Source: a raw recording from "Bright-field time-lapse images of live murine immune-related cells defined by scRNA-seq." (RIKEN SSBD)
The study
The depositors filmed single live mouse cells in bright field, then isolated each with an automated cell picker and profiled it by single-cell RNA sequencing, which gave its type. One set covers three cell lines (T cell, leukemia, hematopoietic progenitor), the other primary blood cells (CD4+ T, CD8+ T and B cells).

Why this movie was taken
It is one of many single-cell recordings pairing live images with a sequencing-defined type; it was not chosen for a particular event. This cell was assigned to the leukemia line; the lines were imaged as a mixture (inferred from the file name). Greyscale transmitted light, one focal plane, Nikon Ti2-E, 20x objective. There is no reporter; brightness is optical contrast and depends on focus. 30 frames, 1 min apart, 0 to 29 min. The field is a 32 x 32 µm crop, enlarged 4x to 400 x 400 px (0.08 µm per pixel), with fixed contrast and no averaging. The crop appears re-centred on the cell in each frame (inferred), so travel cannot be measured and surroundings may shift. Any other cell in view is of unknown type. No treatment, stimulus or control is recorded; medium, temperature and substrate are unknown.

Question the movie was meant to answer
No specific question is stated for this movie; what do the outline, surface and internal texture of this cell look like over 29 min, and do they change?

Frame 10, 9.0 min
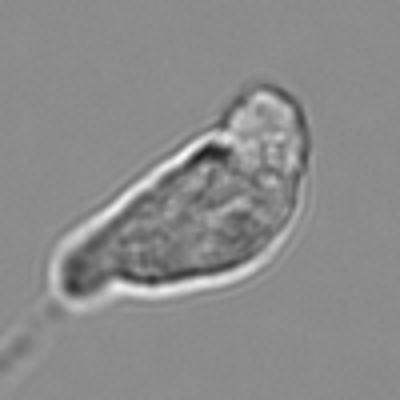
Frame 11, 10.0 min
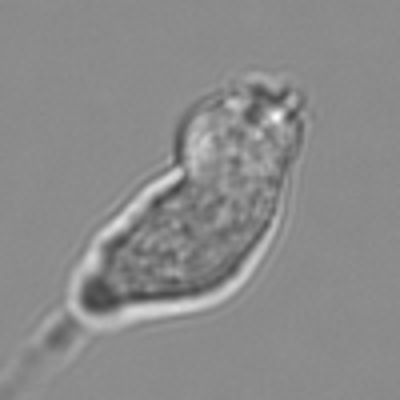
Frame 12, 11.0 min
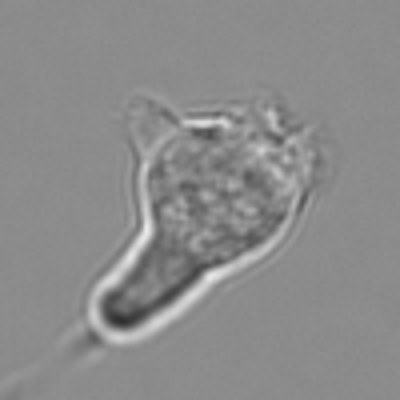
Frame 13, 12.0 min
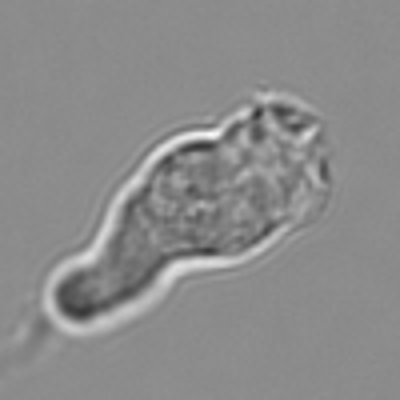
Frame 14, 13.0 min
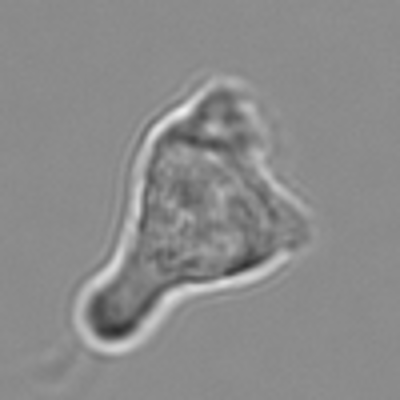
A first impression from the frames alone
The polarised cell reverses its travel without reversing its polarity. From 10 to 13 min the notes measure about 14 µm of rearward displacement along the trailing band, yet the tail stays smooth and narrow and the opposite end keeps ruffling. At 11-12 min the tail retreats while the leading edge holds, so the cell lengthens. A purely rigid drift would not stretch it. Elastic recoil of a tether when front grip is weak would explain both. The displacement rests on the earlier notes' faint-background reference and cannot be rechecked from the re-centred crops; drift plus independent front extension remains possible.

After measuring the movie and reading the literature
Polarised leukemia cell slides backwards, then resumes
In one movie, one crawling mouse leukemia cell slid about 13 µm tail-first over three minutes while keeping its tail and ruffling front in place, then moved forward again; what moved it was not tested.

What is untested comes first: nothing in this 32 µm crop reports liquid flow or force during the event, so its cause is open. The observation is one event in one cell, seen in 1 of 6 movies.

The cell is polarised from about 4 min, with a smooth knob-like tail at lower left, a ruffling front at upper right and a thin blurred band trailing from the tail. Between 10 and 13 min it travels tail-first without swapping ends.

The first reader thought this could not be rechecked because the crop follows the cell. A faint stationary texture links 29 of 29 consecutive frame pairs, and the combined fit closes to about 0.07 µm. In a sister movie an out-of-focus disc holds one recovered position over 12 of 12 frames. In this frame of reference the main cell advances about 33 µm in ten minutes, retreats about 13 µm in three, then advances about 33 µm. Tail, centroid and front retreat by 13.6, 12.8 and 15.7 µm. Of 25 steps, only these three go back by more than 2 µm. Re-centring hides travel, and enlargement and display cannot produce it. Stage drift is unlikely but was not measured in the same minutes, and whether the texture sits on the dish or in the optics is unresolved.

The elastic explanation is weaker. The stretch at 11-12 min exists, but two clean lengthenings elsewhere are as large, so it does not show pulling. The band is aligned with the tail at 10 min, deflected at 11 min and strongly bent at 13 min, so the last 5.5 µm happened with a band that looked slack or pushed. It also sweeps sideways by about 5 µm, and any anchor lies outside the crop. Recoil could have contributed early, and one-minute frames could hide a snap.

Bodily displacement or slip of a loosely held cell is my leading inference, at under even odds. In plate8_80 a rounded leukemia-line cell makes steps of 5-11 µm per minute, though it may have been active. A plate16_84 cell jumps about 13 µm towards its uropod side while leaving focus. Against this, the main cell retreats nearly along its own axis, and plate8_51 holds its tail still while its front swings.

The record has no paper text and one search found no source paper. The nearest paper opened describes tail-attached and gliding Dictyostelium; its passages show no rearward slide with retained polarity. What is left as new is a single unexplained event, worth a faster whole-field recording with free beads.

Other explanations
1. Elastic recoil of an anchored tail fibre when front grip is weak (about 20%). For: path lies close to the band axis; band straight at the start and bent at the end, as relaxation would give; the distal bend in frame 15 lies near where the band lay in frame 14; frames 1 min apart cannot exclude fast snaps within a step. Against: uneven 5.0, 2.1, 5.5 µm steps over 3 min, the last with a deflected band (by eye and); no anchor is in view; the band sweeps sideways about 5 µm at one height between frames 10 and 12; stretch within ordinary variation.
2. Active retreat or loss of front grip with cortical contraction (about 20%). For: front shape changes strongly; movement stays near the cell axis. Against: front keeps ruffling and no rear protrusion forms. No force data.
3. Stage or field drift (about 10%). Against: near-stationary T cells wander about 2-4 µm and a disc holds to 0.2 µm, but these are other movies, not the same minutes. The test of sensor versus dish texture was inconclusive: mean fractional shift 0.19 px, between pixel-locked (0) and uniform (0.25), and 0.12-0.15 in the T-cell movies.
4. Crop or processing artefact (about 5%). Re-centring hides travel and does not create it; no frames were averaged or dropped, enlargement cannot shift cell against texture, and closure is 0.07 µm.

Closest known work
Nearest, PMC3212573 (passages opened): Dictyostelium cells attached only at the tail with the rest free, weakly adhesive cells gliding, and swimming. Same: polarised amoeboid cell, weak or tail-only attachment. Differs: the passages read describe no rearward slide with polarity retained. What is left as new is that one observation in one leukemia-line cell.
PMC9630475 (passages opened): neutrophils with elongated uropods and long trailing fibres; oscillation and reverse migration in channels. Differs: reversals are not tied to a fibre or to retained polarity.
PMC6414652 (passages opened): fibroblasts stretch matrix, and recoil translocates them. Differs: recoil is forward, after rear release, in mesenchymal cells.
PMC2808253 (passages opened): leukemic T cells (CCRF-CEM) with elongated tails that detach so cells move forward. Differs: no rearward movement in the passages read.
PMC3656870 (not opened, abstract): anchored membrane tethers arrest monocytes under AFM.

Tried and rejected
High-gain view saturated. Automatic band angles were unreliable where the band was short or the fit wrapped the cell halo (frames 8, 13, 17, 18, 28; several); the two methods differ (frame 12: 37 and 30 deg; frame 14: -5 and 3 deg). The a check fit at frame 13 (77 deg) contradicts the direction seen by eye and was not used. Matching textures between movies gave no match above spread (z at most 20.4). Granule tracking in plate16_84 picked mixed spots. A fibre anchor could not be found because the distal end is outside the crop.

